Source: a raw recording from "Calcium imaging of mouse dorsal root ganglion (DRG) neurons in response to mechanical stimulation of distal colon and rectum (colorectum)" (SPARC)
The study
The authors image DRGs ex vivo, still connected to the colorectum, to characterise how colorectal sensory neurons respond to mechanical and chemical stimuli and where they lie in thoracolumbar and lumbosacral ganglia. Distension (15 and 60 mmHg) and mucosal shear (20-30 ml/min) come first, then chemicals.

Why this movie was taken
It is one of many recordings across ganglia, mice and stimuli, not chosen for what it shows. It films the L5 DRG of mouse 20200611 (male, 20 weeks, zymosan group) in widefield. VGLUT2 neurons express GCaMP6f, brighter when calcium rises; few of a ganglion's neurons serve the colon. The file name indicates mucosal shear; onset times are not recorded. "Lyr1" may mean a focal layer (unconfirmed). Top: fluorescence, reduced in size. Bottom: same field aligned, each spot's rise over baseline relative to surroundings (black none, white 4%), lightly smoothed in space and time; changes shared by the whole field are hidden, and movement, focus shifts or debris can light it up. Rings or crescents there are probably dust. 175 frames, one kept in 12 of 2100, about 0.2 s apart over about 35 s (timed from this mouse's other recordings), so brief events can be missed. Scale unknown.

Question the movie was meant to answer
Do any neurons in this ganglion change calcium during colorectal mucosal shear, and if so where and when?

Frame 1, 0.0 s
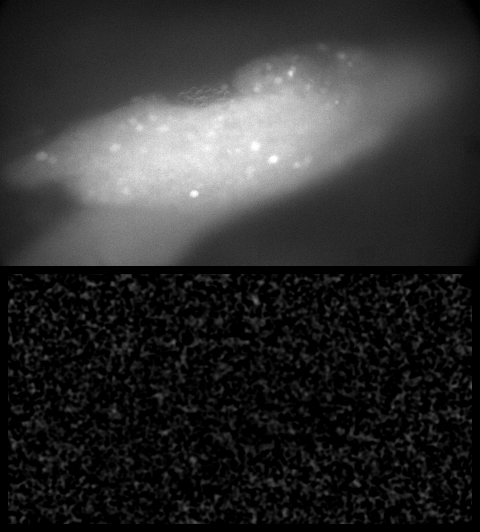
The L5 dorsal root ganglion houses the cell bodies of sensory neurons, each sending one axon branch to the periphery and another to the spinal cord. The tapering ends of the tissue, and the dimmer trunk leaving it, are probably the roots and spinal nerve carrying those axons. In colorectal afferents generally, shear along the mucosa deforms the endings and opens mechanosensitive channels. If spikes follow and invade the soma, voltage-gated calcium channels open and GCaMP6f brightens within a fraction of a second, then fades more slowly as calcium is cleared. Zymosan inflammation of the colon can sensitise such endings in other work. L5 probably supplies mostly hindlimb, so responders here may be few or absent.

The ganglion now looks quiet. A few dozen round somata stand out from a diffuse glow of out-of-focus neurons and axons, several brightly, but resting brightness alone cannot separate strong GCaMP expression from high resting calcium, as in a stressed cell. None of these somata shows a distinct rise over baseline: the change map holds only fine speckle, and its slightly brighter flecks also lie outside the tissue, as expected of noise. A response would be a soma-sized spot that persists over successive frames at a neuron's position.

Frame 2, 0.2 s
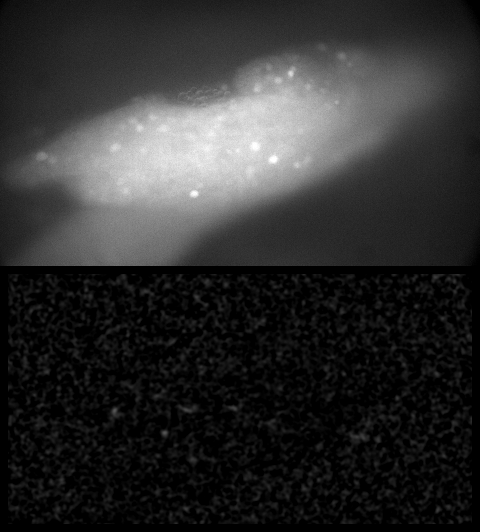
One neuron may still be clearing calcium from activity that preceded the recording. A faint, soma-sized signal lies deep in the cell-rich body, where no distinct soma stands out from the glow. It was already there, hardly weaker, at 0.0 s, so no fresh calcium entry is seen. In another recording of this ganglion a neuron at the same place fires strongly, so a real cell, dim at rest, is more likely here than noise. Whether it had fired just before the frames began is a guess until the signal is seen to fade.

A second faint rise sits on the edge of a resolved soma in the part of the ganglion nearer its narrow end, and the brightest soma at the lower margin keeps a very faint fleck. Both are cells with strong edges, where a slight movement of the tissue could give the same signal.

Two arc-shaped signals in the ganglion body and a patch near its edge are the wrong shape for single cell bodies. Arcs recur at the same places in other recordings of this ganglion, so they are probably dust on the optics.

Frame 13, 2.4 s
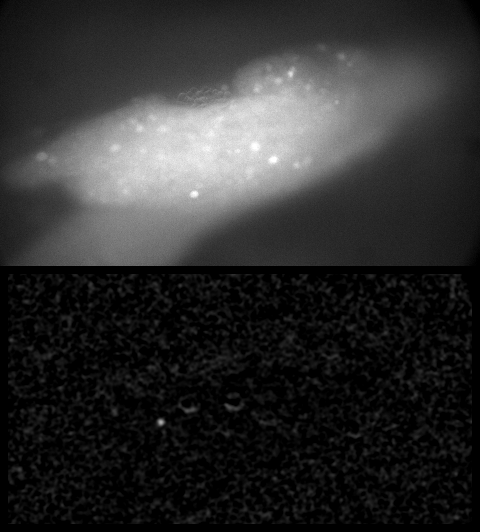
A neuron in the cell-rich body of the ganglion has probably just let calcium into its soma. A compact, soma-sized rise appears within about 0.4 s where there was only noise, and is now the strongest signal in the ganglion, a few percent above baseline. So fast an onset fits a brief burst of spikes opening voltage-gated channels. No distinct soma stands out there, so the cell may lie below focus, its signal diluted by the surrounding glow. One frame cannot exclude drifting debris; a fading tail in place would support calcium.

It is not the deep spot noted earlier, which lies a little more than a soma's width away and has faded by about half over these 2 s. That decline is what a second neuron clearing the end of an earlier transient would show, though the signal is small.

The rise at the edge of the resolved soma nearer the narrow end has also dimmed gradually. Slight tissue movement explains that better than calcium clearance, because it sits off the cell's centre. The two arcs have begun closing into rings, which favours dust. Without a shear onset, neither cell can be called a colorectal responder.

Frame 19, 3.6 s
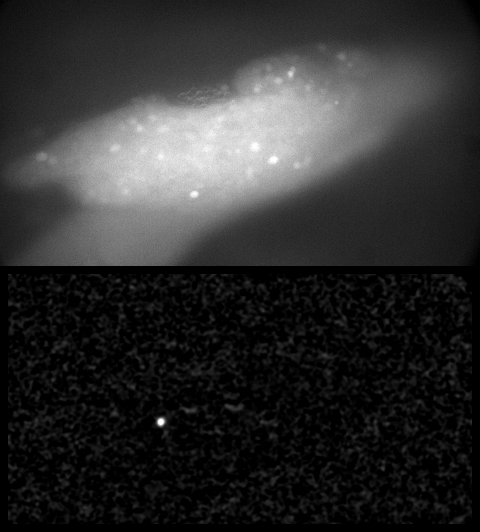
The neuron in the cell-rich body keeps loading calcium, which makes debris or noise an unlikely explanation. Its signal reaches the 4% ceiling of the change map by roughly 3.0 s and stays there without moving. In the fluorescence itself, a small round soma now stands out where only glow was visible at 2.4 s, climbing from about 5% to about 9% above its resting level by 3.2 s and then levelling off. This points to a cell with dim resting GCaMP6f, and my suggestion that it lies below focus is less needed.

GCaMP6f usually peaks within a fraction of a second of a few spikes, so a rise lasting about a second and the plateau after it probably reflect a train of spikes, perhaps with calcium release from stores, more than the brief burst I proposed. In colorectal DRG imaging, signals from single spikes fuse and add together at about 8 Hz (PMC6513768). No neighbouring soma rises with it, which argues against refocusing and suggests a cell-specific input, though spontaneous firing remains possible. The arcs have flattened rather than closed into rings, and remain unlike somata.

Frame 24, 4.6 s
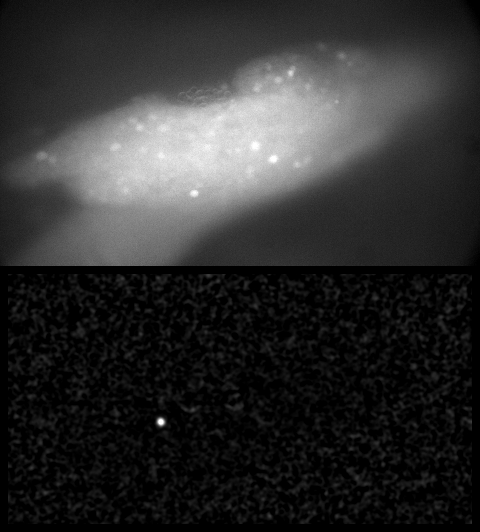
The active neuron still holds raised calcium, about 1.6 s after its signal first reached the 4% ceiling. Its soma stays fixed and saturated in the change map, but stands out slightly less from the glow in the fluorescence than at 3.6 s, so calcium may have begun to fall beneath the ceiling. The fall is too small to be sure of.

A slow decline need not mean continued firing, so I put too much weight on that at 3.6 s. In DRG somata generally, mitochondria take up large calcium loads and release them slowly while plasma-membrane and ER pumps clear the rest, which can prolong a transient after spikes stop.

No second soma joins in, and the cell near the narrow end shows no renewed rise. The response remains confined to one neuron, as expected if few L5 cells serve the colon, but equally compatible with spontaneous firing. The faint crescents beside it persist and still look like dust.

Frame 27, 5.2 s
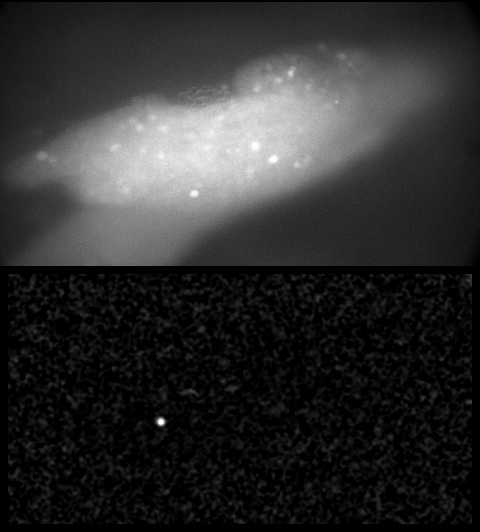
The active neuron still holds its calcium high, about 2.2 s after its signal first reached the 4% ceiling. Its soma stays saturated in the change map, and its fluorescence shows no clear further fall, so the slight decline I suspected at 4.6 s is not confirmed. Calcium must be leaving this cell slowly or still entering. Prolonged firing and slow mitochondrial release both remain possible, and the ceiling hides small pulses that could tell them apart.

The faint crescents beside it have switched from lower to upper arcs, together, while the neuron's spot has not moved. This is what fixed dust would do if the ganglion shifted slightly and the frames were realigned to the tissue, so the neuron's signal belongs to the tissue. Flow or colon movement might cause such a shift, but it does not date the shear onset.

No other soma has joined in.

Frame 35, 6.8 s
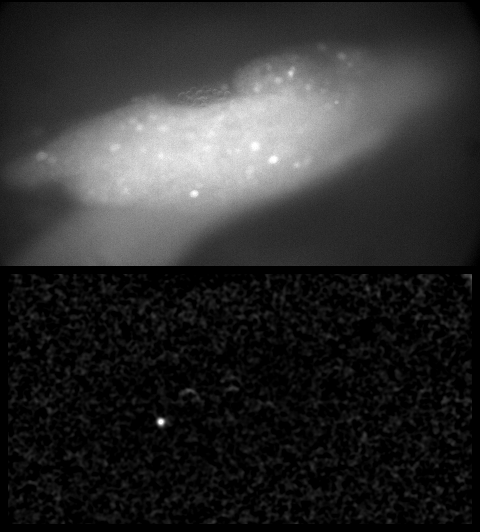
The active neuron has probably begun to clear its calcium, though slowly. About 3.8 s after its signal first reached the 4% ceiling, the soma's centre is still saturated in the change map, but the saturated core is slightly smaller than at 5.2 s, and the soma stands out a little less from the glow in the fluorescence. The change is small, so it needs a continuing fall to confirm it.

A decline this gradual, with no visible renewed rise, would fit a cell whose firing has slowed or stopped while pumps work against calcium leaking back from mitochondria. Low-rate firing could look the same, because the ceiling hides small pulses at the soma's centre.

No other soma has joined in, including the brightly resting ones, so the activity remains specific to this one neuron. The crescents have lengthened into wider arcs without becoming soma-shaped, and still look like dust shifting against the tissue.

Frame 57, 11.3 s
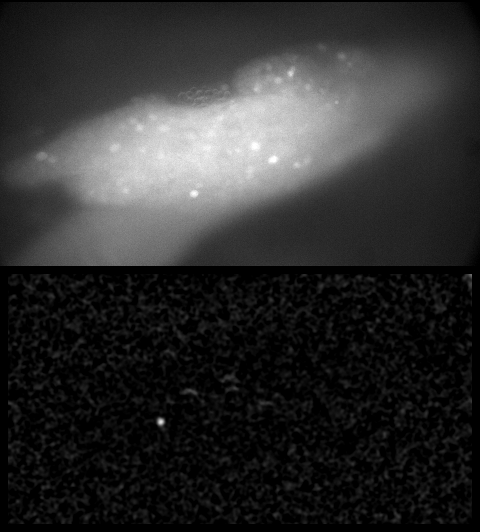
The active neuron is clearing its calcium, which confirms the slow fall I suspected at 6.8 s. Its signal dropped below the change map's ceiling at about 8 s and now stands at roughly four-fifths of it. In the fluorescence the soma is harder to pick out, but it still holds about 6% above rest, around two-thirds of its peak, so recovery is far from complete.

GCaMP6f itself releases calcium within about a second or less, so a fall lasting several seconds must mostly reflect the cell's own calcium. Pumps probably work against slow mitochondrial release, or sparse firing keeps topping the calcium up. Now that the signal is below the ceiling, renewed strong bursts should show as steps up; since 8 s there are only wobbles no larger than those of quiet tissue, which weakens the case for repeated bursts. If shear is still flowing, the ending could be adapting; if it has stopped, this is simple recovery.

No other soma responds, and the shifting arcs still behave like dust.

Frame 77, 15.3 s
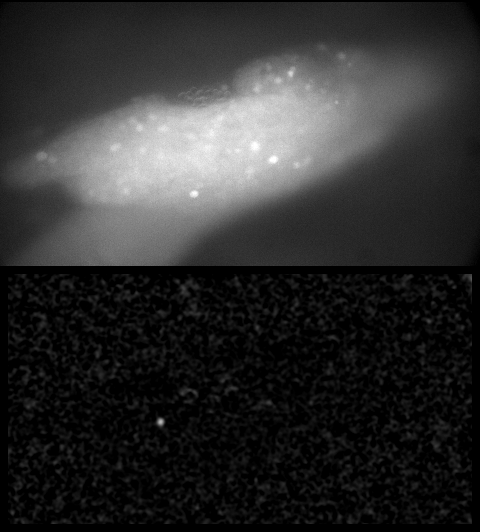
The active neuron keeps clearing calcium, but slowly. About 12 s after first reaching the 4% ceiling, its soma stands at roughly two-thirds of that ceiling in the change map. In the fluorescence, where it is hard to pick out from the glow by eye, it still holds about 5% above rest, a little over half its peak.

No step up appears over these 4 s, so strong repeated firing is unlikely to be holding calcium up. The shallow tail would fit mitochondria handing stored calcium back to the cytosol almost as fast as pumps export it, although sparse single spikes could be too small to see.

The rest of the ganglion, including the dense cluster of somata near the opposite end, shows only noise. The response remains that of one cell, and a single transient without a known shear onset cannot separate a colonic afferent from spontaneous activity.

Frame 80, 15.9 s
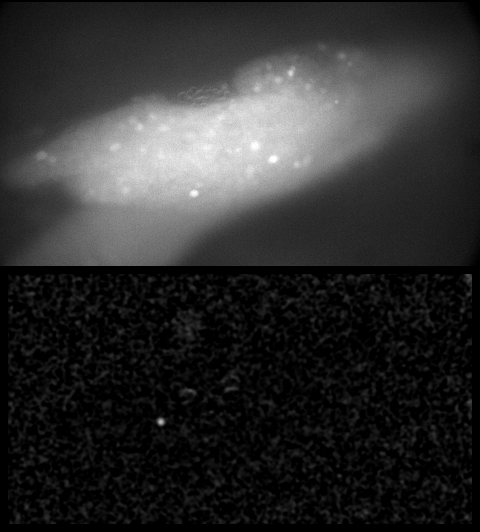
The active neuron's calcium is essentially unchanged over this 0.6 s. Its soma keeps about the same size and brightness in the change map, below the ceiling, with differences no larger than frame-to-frame flicker. That fits the slow tail already described: over so short a time the expected fall is too small to see, and no upward step marks a fresh burst of spikes.

A faint, diffuse patch has entered from the edge of the field and is travelling through the bath toward the ganglion's upper margin, where there are no somata. It is also much broader than a cell body, so it is not a neuronal response. Because it moves while the neuron and the resolved somata stay in place, material drifting in the bath fluid, probably out of focus, explains it better than movement of the ganglion. The crescents look a little sharper, which a slight shift against fixed dust would explain. No second neuron is recruited.

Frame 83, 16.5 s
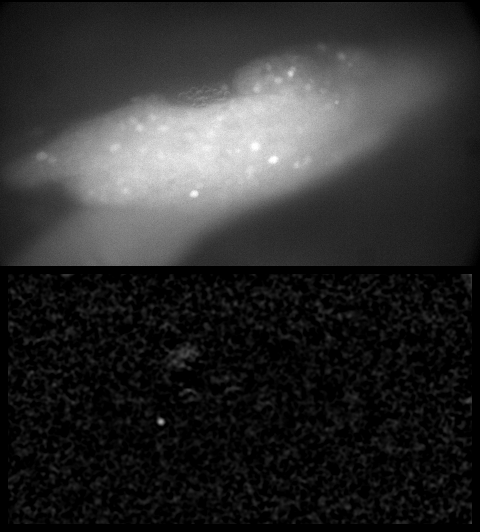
The active neuron's calcium is still falling too slowly to follow over 0.6 s. Its soma may be slightly dimmer and smaller in the change map than at 15.9 s, but the difference is within flicker. No upward step marks a fresh burst of spikes, so the cell probably remains in the same slow recovery, with pumps working against calcium leaking back from its stores.

The diffuse patch in the bath advances steadily to the ganglion's upper margin, while the neuron stays put and the crescents barely shift. Tissue movement would not carry one patch along by itself, so this is probably material drifting in the bath fluid, perhaps shed tissue or a detached cell. If it crosses the ganglion it could briefly mimic activity there, but a travelling signal broader than a soma would not be a neuron. No second neuron is recruited.

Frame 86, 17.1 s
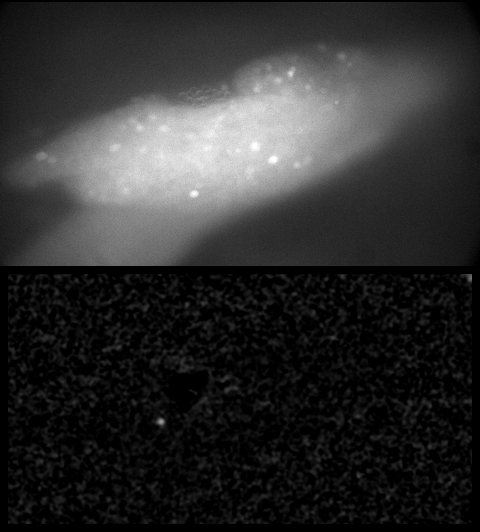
The active neuron stays in slow recovery: its soma holds a steady rise below the change map's ceiling, with no step up to mark new spikes and no other soma joining in. It may look slightly dimmer and softer-edged than at 16.5 s, but this is barely beyond flicker.

The new event is probably not neuronal. As the diffuse patch at the ganglion's margin fades, a dark, sharp-edged wedge spreads from there into the cell-rich body over about 0.6 s. Neurons losing calcium together would not share an advancing straight edge, so something drifting in the bath is probably shading the tissue. Such material could scatter the ganglion's glow over the dark bath, then block it over bright tissue, so my warning at 16.5 s that it might mimic activity needs reversing: it mainly hides it. Local tissue movement remains possible. The wedge is nearing the active neuron, so a sudden drop there soon could be shading rather than calcium clearance.

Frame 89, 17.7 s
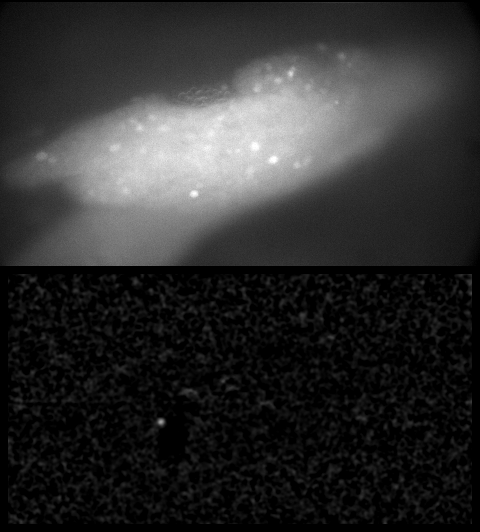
The active neuron is still in slow recovery: its soma holds a steady rise below the ceiling, with no upward step to mark new spikes. The sudden drop I warned of at 17.1 s has not come. The dark patch passes just beside the soma, at most grazing its edge, and moves on toward the ganglion's lower margin. Small differences in the neuron's brightness should not be read as calcium while the patch is close, because its signal is measured against those shaded surroundings.

The tissue behind the patch returns to ordinary noise within a few tenths of a second. Somata that had truly lost calcium would not recover together in the wake of a moving shadow, and the resolved somata do not shift, which weakens local tissue movement. Material drifting in the bath therefore remains the best explanation, probably carried from the upper margin across the ganglion. No second neuron visibly responds, though a weak response under the shade would be hidden.

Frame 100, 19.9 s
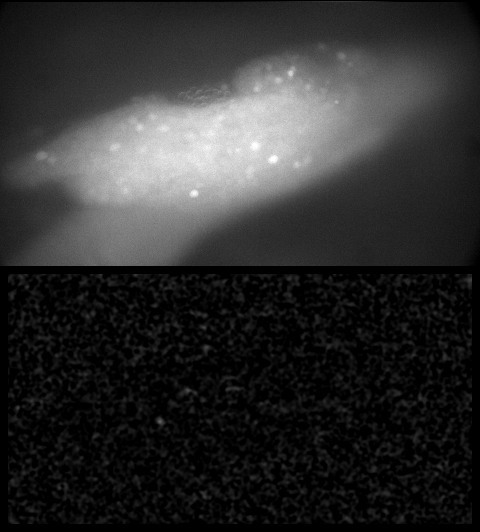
The active neuron is clearing its calcium somewhat faster over this interval. Its soma, still fixed in place, falls from about 0.6 of the change map's ceiling to little more than a third over 2 s, and in the fluorescence from about 4% to about 2.5% above rest. Shading of its surroundings may have inflated the signal at 17.7 s, but the soma stays dimmer after the drifting material has left, so calcium has fallen.

The fall is about twice as steep as over the preceding few seconds, yet similar to the one at about 7 to 8 s, so it need not mark a new phase. Sparse firing that comes and goes would make a decline uneven. In sensory neurons generally, a shoulder on the falling limb reflects mitochondria buffering calcium (PMC3481352), and the pumps meet less leak once that store is spent, but so short a stretch cannot show that.

The drifting shadow crosses the lower margin, then reappears as a brighter patch over the dim bath beside the trunk before leaving the field. This supports material that scatters light over dark bath and blocks it over bright tissue. No second neuron responds, including where the shadow had passed.

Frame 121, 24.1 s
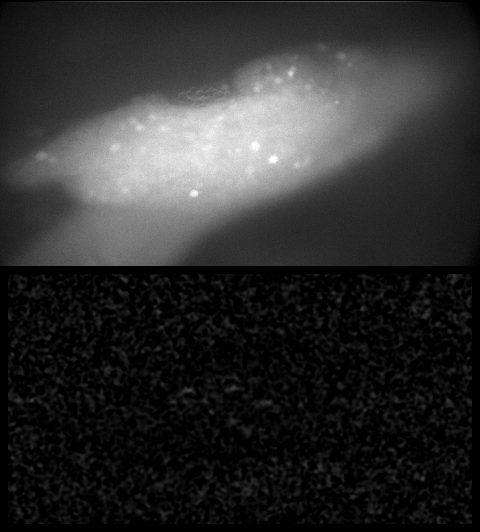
The active neuron has restored most of its calcium balance, though probably not all of it. Its soma holds about a third of the change map's ceiling at 20.5 s and about a quarter until 21.9 s, then drops to near noise by 22.3 s. In the fluorescence it goes from about 2.5% above rest to just over 1%, roughly a seventh of its peak, and stays there to 24.1 s. Some 22 s after onset a small excess of calcium therefore probably remains.

Taken over the whole recovery since about 7 s, the cell has lost calcium signal at a fairly even rate, with the half-way point at about 16 s, so I see no long shoulder followed by a sudden collapse. A steady loss would fit clearance limited by a slow supply from mitochondria, or firing that thins out gradually; the frames do not separate them.

A flat streak appears in the ganglion body toward the broader end from 22.7 s, but it is elongated like the crescents and probably reflects dust or slight movement, not a second neuron. No soma responds anew, and whether shear is still flowing is unknown.

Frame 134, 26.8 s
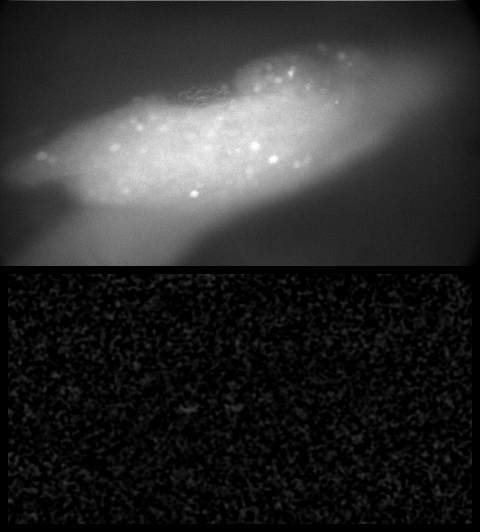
The active neuron reaches rest. The faint excess it still held at 24.1 s persists to about 25.5 s and is then lost in the noise, so its pumps have restored calcium close to baseline some 23 s after the rise began. No renewed rise has interrupted this, so no further burst large enough to detect has followed. If shear is still flowing, its ending has probably adapted or is no longer driven; if the activity was spontaneous, it occurs rarely. The frames cannot tell these apart.

No other neuron responds. The flat streak toward the broader end fades into speckle by about 25 s without ever becoming soma-shaped, so it gives no support for a second responder. The paired crescents flip together from upper to lower arcs between 26.4 and 26.8 s, as they flipped the other way at 5.2 s. This again fits the ganglion shifting slightly against fixed dust, and no soma brightens with the shift.

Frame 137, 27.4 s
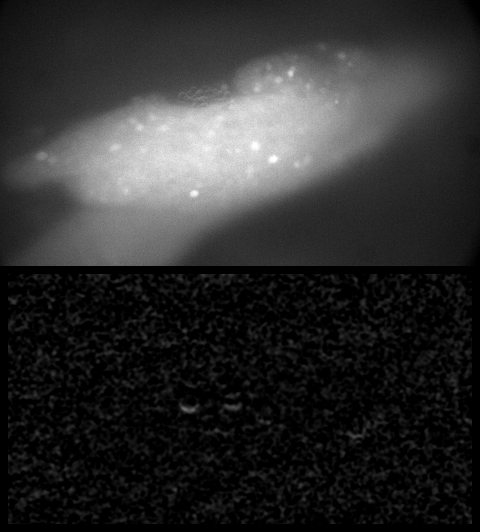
The ganglion's neurons stay at rest, but the tissue has probably moved a little further. No soma-sized rise appears over these 0.6 s, and the neuron that fired earlier shows no renewed calcium entry, now about 2 s after its last faint excess faded.

What strengthens instead is the pair of crescents. They sharpen by 27.0 s and then persist, with weaker arcs appearing at the same time nearby and at the ganglion's lower margin, next to the bath. Separate neurons would be unlikely to share one onset and a curved shape, and the marginal arc has no resolved soma beneath it. Arcs also lie at these places in other recordings of this ganglion. A small shift of the whole ganglion against fixed dust explains them all better. Flow or colon movement pulling through the attached nerve might cause the shift, but so could the bath, so it does not date the shear. If the colon did move, it evoked no somatic calcium rise detectable here.

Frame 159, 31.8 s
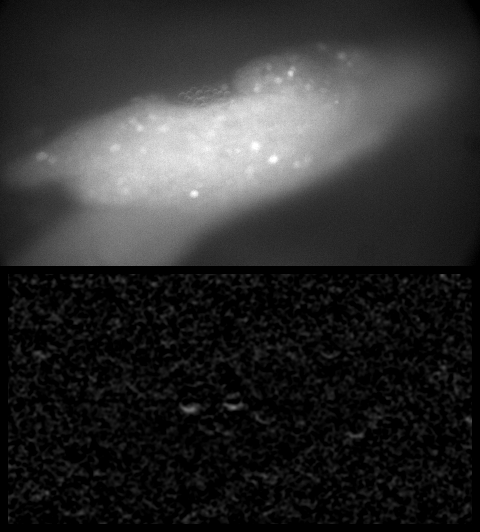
The ganglion's neurons remain at rest. The cell that fired earlier shows no renewed soma-sized rise, now about 6 s after its last faint excess faded, so any firing since has been too weak to register in the soma. This leaves one large, slow transient and no sign of a repeat, which argues against vigorous, sustained drive to this cell. It still cannot separate an adapted colonic ending from rare spontaneous firing.

The paired crescents keep the same lower-arc orientation throughout, so the tissue has probably settled in its slightly shifted position. Further weak arcs, facing the same way, show near the dense cluster of somata at the broader end and also in the bath, where there are no neurons. None fills into a round cell body. Arcs that share one orientation over tissue and bath alike fit fixed dust better than calcium entry, so none is evidence of a second responder.

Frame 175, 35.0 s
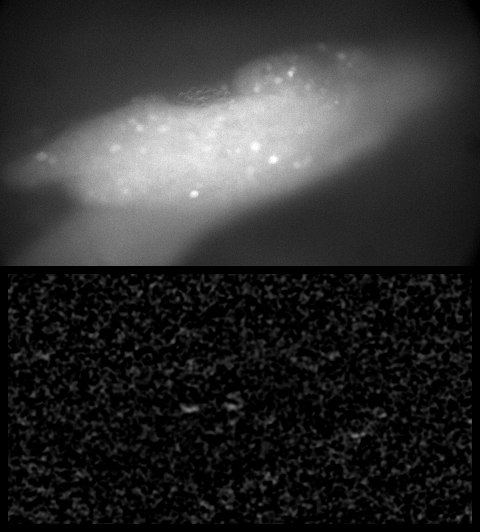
The ganglion's neurons stay at rest to the end of the recording. The cell that fired earlier shows no renewed rise, about 9 s after its last faint excess faded, and no other soma brightens. At 35.0 s the speckle strengthens over tissue and bath alike, so it is not many neurons taking up calcium together; the smoothing over time probably has fewer frames to average at the recording's end. The paired crescents keep their lower-arc orientation, as expected of dust against tissue that has settled.

Over 35 s, one neuron in the cell-rich body gave the only large response: a rise from about 2.2 s, a slow and fairly even fall, and recovery by about 25.5 s. A second, close by, was probably finishing an earlier, weaker-seen transient during the first 4 s. That sparse activity would fit a ganglion with few colonic afferents, but without a shear onset or a repeated response, the first cell remains only a candidate. Weak spiking, or responses in somata buried below focus, could have been missed, and one cell cannot show whether zymosan sensitised it.

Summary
Somata in this L5 ganglion belong to sensory neurons whose peripheral endings can turn mechanical force into spikes. Spikes reaching a soma open calcium channels, and GCaMP6f brightens. Most resolved somata, including the brightest, stayed quiet throughout. One neuron in the cell-rich body, dim at rest, brightened from about 2.2 s, passed the change map's 4% ceiling and peaked at about 9% above rest in the fluorescence by 3.2 s. It held near that level to about 7 s, fell below the ceiling at about 8 s, was at half its peak near 16 s, a little over 1% above rest at 24.1 s, and back to baseline by about 25.5 s, with no repeat by 35.0 s. Probably a train of spikes loaded the soma, then pumps cleared calcium against slow mitochondrial release; sparse continued firing could also prolong it. A second, nearby neuron was probably ending an earlier transient: a faint signal there, about 2% above its later level, faded over the first 4 s. Material drifting through the bath shaded the ganglion around 17 to 18 s, and small tissue shifts moved dust crescents, but neither explains the main fixed, soma-sized signal.

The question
The movie answers this partly. One neuron in the cell-rich body clearly changed calcium: it is absent at 0.0 s, strong at 5.2 s, weaker at 15.9 s and almost gone at 24.1 s. Its fixed place, round shape and smooth time course, seen in both the change map and the fluorescence, support a real transient. Whether shear caused it cannot be said, because shear onset is unrecorded and the event never repeated. In another shear recording of this ganglion, at a second focal layer, the same place stayed quiet. In one distension recording at that layer, a blurred soma there rose weakly several times, so it may be excitable from the gut or fire spontaneously. In earlier work on this preparation only 7 of 791 colorectal afferents lay in L5, and all answered strong distension, none being of a shear-sensitive class (PMC6513768), so a shear response here would be unusual. Weak or brief responses, deep somata and changes shared across the field could have been missed.

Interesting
1. The active neuron recovered slowly and at a fairly even rate, losing about a third of a percent per second for some 20 s after a plateau, rather than decaying quickly at first and then slowly. GCaMP6f is too fast to cause this. A steady mitochondrial leak against the pumps, or firing that thins out, could. The shape is fairly sure, the mechanism a guess. Soma recording, and block of mitochondrial uptake or sodium-calcium exchange, would test it.

2. The responder was dim at rest, whereas the brightest somata stayed silent. The neighbour suspected of an earlier transient was also dim, and fired strongly late in a distension recording of this ganglion. Bright cells may express more GCaMP, be stressed, or simply not serve the stimulated tissue. The contrast is clear, but two cells prove little. A final high-potassium pulse and a viability dye would show which cells can respond; retrograde colonic label would identify afferents.

3. No neighbour fired with the active neuron, despite the zymosan group. In other work, colonic inflammation raised dye coupling between DRG neurons, though only to about 12% of cells (PMC4602093), and inflammation elsewhere brings spontaneous calcium transients in lumbar ganglia (PMC11017743). Coupling was not evident here, but weak spread could be missed. Unstimulated recordings, and repeated stimulation in control and zymosan ganglia with and without gap-junction blockers, would separate these.

